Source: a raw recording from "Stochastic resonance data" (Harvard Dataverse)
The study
The authors inject sine-wave or noise currents of different amplitudes into isolated rabbit sinoatrial node (heart pacemaker) cells under perforated-patch current clamp, with calcium imaging, to examine the role of stochastic resonance (whether added noise can help a system respond).

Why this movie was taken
It is one of forty calcium recordings with noise, not chosen for what it shows; some may be repeat trials on one cell. No current is injected at 0-10 s (frames 1-250, the movie's own baseline); 62.5 pA white-noise current is injected through the pipette at 10-20 s (frames 251-500). Timing follows the protocol and is consistent with the voltage trace, which is not shown. No drug is listed. Left: calcium indicator fluorescence (dye not recorded), grey, fixed contrast. Right: same field as smoothed dF/F, black 0 to white 0.18; F is each pixel's slowly varying 25th percentile, so values are relative, and movement or focus shifts also show. 500 frames, 40 ms each, 0-20 s; each averages 4 camera frames (100 per second, inferred), binned 2x2. Pixel size unknown. Other cells or debris may be in view; straight horizontal steps or fine grids are probably camera artefacts. The stack may have been filtered in time.

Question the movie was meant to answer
Does the cell's calcium activity differ between the 10 s without current and the 10 s with noise, and if so, how, when and where?

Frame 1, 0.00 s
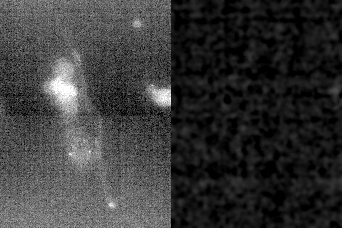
The cell being filmed is an isolated rabbit pacemaker myocyte, probably the dim, slender body running lengthwise through the field with tapering ends. The very bright mass against its upper half could be a thick part of this cell, a second rounded cell or dye-loaded debris, as could the separate bright body at the field edge; brightness alone does not show which is alive or patched.

In sinoatrial cells generally, ryanodine receptors release small local calcium signals from the sarcoplasmic reticulum during diastole. Sodium-calcium exchange turns that calcium into inward current which, together with HCN and calcium-channel currents, carries the membrane to threshold. L-type calcium entry then triggers release throughout the cell, and SERCA and the exchanger clear it before the next beat. When this coupling is weak, a cell may fire irregularly or fall silent, giving only local releases. The experiment asks whether random current through the perforated patch, starting at 10 s, lifts subthreshold fluctuations to threshold.

At this moment, with no current, the cell is between transients or not firing: dF/F shows only noise-level mottling, with no cell-shaped rise and no convincing local release. One frame cannot separate a diastolic pause from dormancy.

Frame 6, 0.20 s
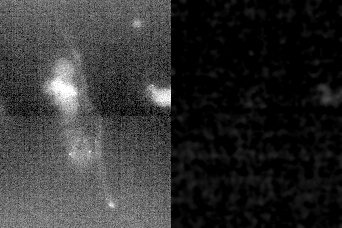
The slender cell still produces no transient. Its dF/F stays at background mottling along its length, as does the bright mass against it, so 0.2 s of quiet adds little: a diastolic interval in these cells usually lasts longer than this.

The separate body at the field edge is the one active place. A local rise appears in its upper part at 0.04 s, weakens, then returns more compactly nearer its middle at 0.16 s and breaks into a fainter irregular patch by 0.20 s. If this body is a living, calcium-loaded cell, ryanodine receptor clusters are probably releasing calcium at shifting sites, as small or wandering waves that fail to recruit the whole cell. Slight motion of such a bright edge could also produce shifting patches, and its raw outline barely changes, so neither reading is settled. Either way, with no current injected and no matching rise in the slender cell, this flicker should not be counted as that cell's beat.

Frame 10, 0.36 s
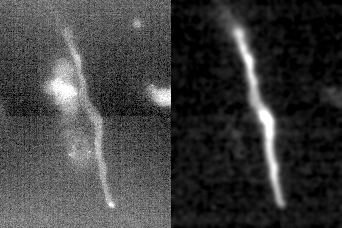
The slender cell fires a spontaneous beat, well before any current is injected, so it is alive, excitable and not dormant. Calcium first rises locally in its middle, beside the bright mass, at 0.24 s. By 0.28 s that release has strengthened and spread both ways, with a faint rise along the lower half. By 0.32 s nearly the whole length has risen, and it is brighter still at 0.36 s, strongest near the bend.

The jump from a local patch to the whole cell within about 40 ms is probably too fast for a diffusing calcium wave. An action potential opening L-type channels all along the membrane fits better. The earlier patch looks like late-diastolic ryanodine receptor release, which may have helped reach threshold through sodium-calcium exchange, though without voltage its causal role is unproven.

The bright mass does not join in, so it is probably not a thick part of this cell, as I had allowed. The edge body keeps flickering independently.

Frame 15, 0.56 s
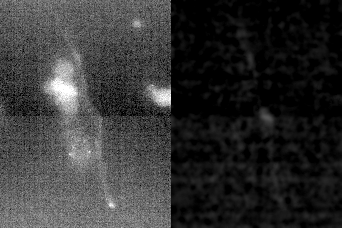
The slender cell is ending its beat and clearing the calcium it released. The transient holds near its peak until 0.40 s, begins to fall by 0.44 s, drops most steeply over the next 80 ms and is almost at background by 0.56 s, roughly 0.3 s after the first local rise. The two end segments fade together with no retreating front, as expected if one action potential triggered release throughout and SERCA and sodium-calcium exchange act all along the cell. That supports a fired beat over a wave.

The stretch just above the bend, where the beat began, falls first: by 0.44 s it is well below its peak while both halves beyond it are still bright. Ryanodine receptors that opened early have probably closed early, or their local store had emptied sooner.

The bend itself is slowest, keeping a faint patch at 0.56 s. It may hold the nucleus, which calcium leaves slowly, or be thicker, with less membrane per volume. A leftover of this decay should not be counted as a new local release.

The edge body makes another brief patch at 0.44 s, still on its own timing.

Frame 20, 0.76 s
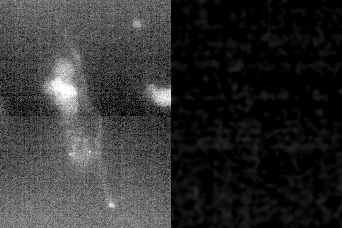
The slender cell completes its calcium clearance and enters diastole. The patch at the bend fades in place, weaker at 0.60 s, barely there at 0.64 s and lost in the mottling by 0.68 s. It neither spreads nor rekindles, which supports residual calcium from the beat rather than a new release. It outlasts the rest of the cell by only about 0.1 s, so a modest local delay in removal is enough to explain it; nucleus or thickness remains undecided.

From 0.68 to 0.76 s no local release stands out anywhere along the cell. SERCA is probably still refilling the sarcoplasmic reticulum and ryanodine receptors recovering from the last release, so early diastole is when spontaneous release is least expected. Releases too small or brief for this smoothed signal could be missed. The next beat's timing will show whether this cell paces regularly without current.

The edge body makes another faint flicker at 0.60-0.64 s that the slender cell does not follow.

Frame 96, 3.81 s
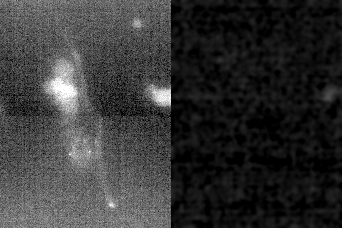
The slender cell is pacing itself. Since its first beat it has fired four more whole-cell beats without injected current, peaking at 1.12, 2.00, 2.73 and 3.45 s, at intervals of about 0.7-0.9 s. In the last, after a quiet stretch, a faint rise at the bend at 3.29 s strengthens by 3.33 s while most of the cell is still at rest. Nearly the whole length has risen by 3.37 s; calcium is fading at 3.53 s and back to background by 3.73 s.

Each of these beats begins at the bend or just above it, 40-120 ms before the rest of the cell. That recurring early focus suggests a favoured ryanodine receptor release site, perhaps with denser clusters or a fuller sarcoplasmic reticulum. Exchanger current from it could help bring the membrane to threshold, but it might also be the first place to respond to an action potential already under way. A faint spot near the upper end at 3.33 s may be a second site. The bend again clears last, so larger local release joins nucleus or thickness as an explanation.

The edge body flickers off-beat at 3.25 and 3.81 s.

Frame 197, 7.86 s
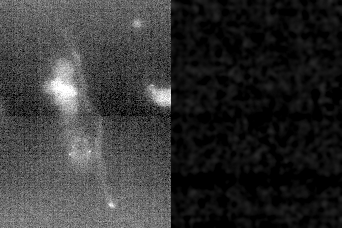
The slender cell's rhythm falters in this stretch: release continues, but once it fails to become a beat. After a full beat at 4.21 s, which starts together at the upper end and just below the bend, calcium rises at the upper end alone from 4.65 s and dies there. From 4.77 s a second release starts below the bend and creeps up through it until 4.93 s, covering only about a quarter of the cell. No whole-cell transient follows until 5.89 s, 1.7 s after the last one. These look like small waves of ryanodine receptor release passing from cluster to cluster, as described in rabbit pacemaker cells (PMC11592670), whose exchanger current probably did not bring the membrane to threshold. Without voltage that is an inference.

The next wave, at 5.65 s, spreads both ways from the bend and is overtaken about 0.15 s later by a full beat. Beats at 6.57 and 7.33 s restore the earlier interval, so SERCA and the exchanger still refill and clear the cell.

At 7.33 s the first rise lies just above the bend, and that segment also dims first, while the bend keeps the last patch. Early release and late clearance may thus be separate sites.

The edge body flares at 7.17 s before this beat, but also between beats.

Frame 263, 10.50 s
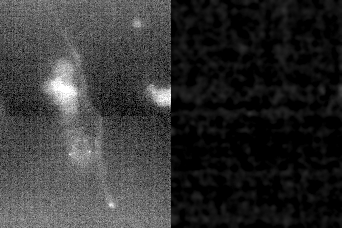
The slender cell had stopped producing whole-cell beats before the noise began. Its last full beat peaks at 8.14 s. At 8.50 s calcium rises at the bend and spreads both ways over about 0.12 s, but reaches only about 30% of the cell's length; at 9.22 s a similar wave reaches about half that peak at the bend and fades by 9.4 s. The rest of the cell brightens barely or not at all. Ryanodine receptors therefore still release calcium on a roughly beat-like schedule, 0.7 s apart, but the release stays local. Probably the exchanger current it drives no longer lifts the membrane to threshold, or an underfilled store weakens it; without voltage these cannot be separated.

After 9.4 s even the local waves stop, and no release stands out up to 10.50 s. Noise current entering at 10 s thus meets a cell already in a pause and triggers no beat in its first half second. The membrane's capacitance probably smooths out the fastest fluctuations, and the slower ones may not have reached L-type channel threshold. Because the pause began first, noise did not cause it.

The edge body flares at 10.10 s and again at 10.42 s. It was active throughout the baseline, so these flares need no injected current.

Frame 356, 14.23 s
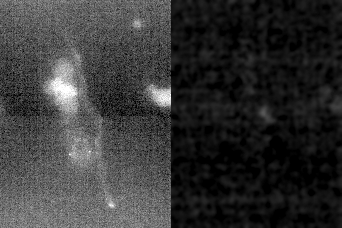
The slender cell returns to regular whole-cell beating during noise. A local rise at the bend at 10.82 s becomes a full beat by 10.90 s, about 0.9 s after the current began and 2.8 s after the previous full beat. Beats follow at 11.86, 12.63, 13.31 and 13.99 s, so the interval settles to about 0.7 s, close to the quickest of the baseline. Random depolarizing current may have carried local release to threshold, but a cell that recovered by itself after 5 s could do so again.

Before the 12.63 s beat, a small wave starts at the bend at 12.34 s and moves up for 0.2 s. When the whole cell then fires, the stretch the wave has crossed brightens less than usual, as it also does at 11.86 s. That fits ryanodine receptors still refractory, or a store partly emptied, and marks the early rise as a separate release, not a fast response to the action potential.

The starting sites now change. At 13.15 s the upper end leads, and at 13.79-13.87 s the lower half and then the upper end rise while the middle stays dark. The lower rise travels about a sixth of the cell's length in 0.1 s, much slower than the beat that follows. The bend still clears last.

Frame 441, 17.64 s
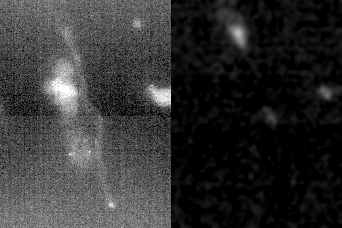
The slender cell keeps firing steadily in noise, with full beats at 14.67, 15.43, 16.19 and 16.91 s and no failure. Clearance by SERCA and the exchanger still looks normal, and the bend again keeps the last patch. The cell straightens as the 16.91 s transient develops, so contraction accompanies it.

The upper end now tends to rise first: together with the lower half at 14.59 s, then alone at 15.27 s, from 15.99 s in the run-up to the next beat, and at 16.75 s. Its lead over the rest of the cell is about 40-120 ms. At 15.83 s the bend releases calcium as a small wave that largely fades before the whole cell fires, so more than one site can ignite within a single diastole. Late-diastolic ryanodine receptor release at several sites, whose exchanger currents add up, would explain this; an action potential should recruit all segments nearly at once.

The cell is quiet again from 17.23 s. From 17.60 s calcium rises at the upper end, strongly by 17.64 s, with only a weak rise at the bend. The upper end's repeated lead differs from most baseline beats. Injected current might favour it, but it had also released calcium at 4.13 and 4.65 s without current, so slow drift in store load or ryanodine receptor readiness is equally possible.

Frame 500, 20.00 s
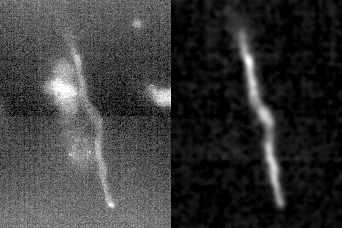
The slender cell fires regularly to the end of the noise period, with beats at 17.76, 18.44, 19.16 and 19.96 s, 0.7-0.8 s apart. Every local release is followed by a whole-cell beat, unlike the failures before the noise.

The upper end starts the first three. The clearest is at 18.20 s, when it brightens and begins to fade before the rest of the cell rises at about 18.32 s; when the beat arrives, that end gives a second, smaller peak. A site that has just released probably has refractory ryanodine receptors or a depleted store, so it answers the action potential weakly. This supports true early release there.

For the last beat the lead returns to the bend. A faint rise at 19.72 s strengthens by 19.80 s, the upper end joins at 19.84 s, and whole-cell release follows by 19.92 s. The initiation site is thus mobile: noise has not fixed it at the upper end, although that end led more often here than in the baseline. Exchanger current from such releases may help reach threshold.

The cell was active in both periods, so no dormant cell has been awakened.

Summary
The slender pacemaker cell beats spontaneously. Local ryanodine receptor release usually leads a beat by 40-200 ms, then calcium rises along the whole cell within about 40-80 ms, probably because an action potential opens L-type channels. SERCA and sodium-calcium exchange then probably clear it; a beat lasts about 0.3 s, with the bend last.

The first six beats came every 0.72-0.88 s, up to 4.21 s. The cell then released calcium locally at 4.65-5.05 s, at the upper end and at the bend, without a beat. Beating resumed at 5.89 s and stopped after 8.14 s; local waves at 8.50 and 9.22 s covered about a third of the cell, then it fell silent. No full beat came for 2.8 s, a pause that began before the noise and ended at 10.98 s. After that, beats came every 0.68-0.88 s to the end.

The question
Yes, activity differs, but one trial cannot show that noise is the cause. There were 10 full beats without current and 13 with noise. The interval while beating hardly changed (median 0.76 and 0.74 s); the difference is that local releases failed at 4.65-5.05, 8.50 and 9.22 s without current, while after the restart in noise every one was followed by a beat. Full transients were about 10% smaller in noise (mean dF/F along the cell 0.123 and 0.111), partly because early releases blunt the response where they occurred.

Initiation also shifted. Nine of ten baseline beats and the first three in noise began at or near the bend; in eight of the last ten, the upper end rose before the middle and bend. This began 3 s after noise onset, and the upper end had already released calcium at 4.13 and 4.65 s, so it is not tightly tied to the current.

Noise may have helped local release reach threshold, but the first 4 s were equally regular without it, and the cell recovered unaided at 5.9 s. In another trial of what appears to be the same cell, with weaker noise (12.5 pA), full beats fell from six to two, so its state varies between trials and noise does not always restore firing.

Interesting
1. Release continues when beating fails. The waves at 8.50 and 9.22 s keep nearly the beat interval but stay local, as if the calcium clock ran on while its coupling to the membrane weakened; the store may also have been underfilled. High confidence in the pattern, low in the cause. Align voltage with calcium, and test store load with rapid caffeine during a pause.

2. Sites that release early respond less to the beat that follows. The earlier the upper end leads, the smaller its peak relative to the rest of the cell, and the middle shows the same trend. Local refractoriness or depletion would explain this and marks these rises as separate releases. Fairly confident. Slow the cell, or trigger beats at set delays after a local release, and measure recovery.

3. The bend holds calcium longest, yet often releases first. In heart cells generally, nuclear calcium both rises late and decays slowly (PMC6373492), so a nucleus could explain the slow clearance but not the early release; dense release clusters beside it might. High confidence in the slow clearance, low in the cause. Stain nuclei and ryanodine receptors.

4. The edge body flickers in both periods, mostly between beats. During noise its flares tend weakly to coincide with the cell's beats, which could be chance, mechanical tugging or real coupling.

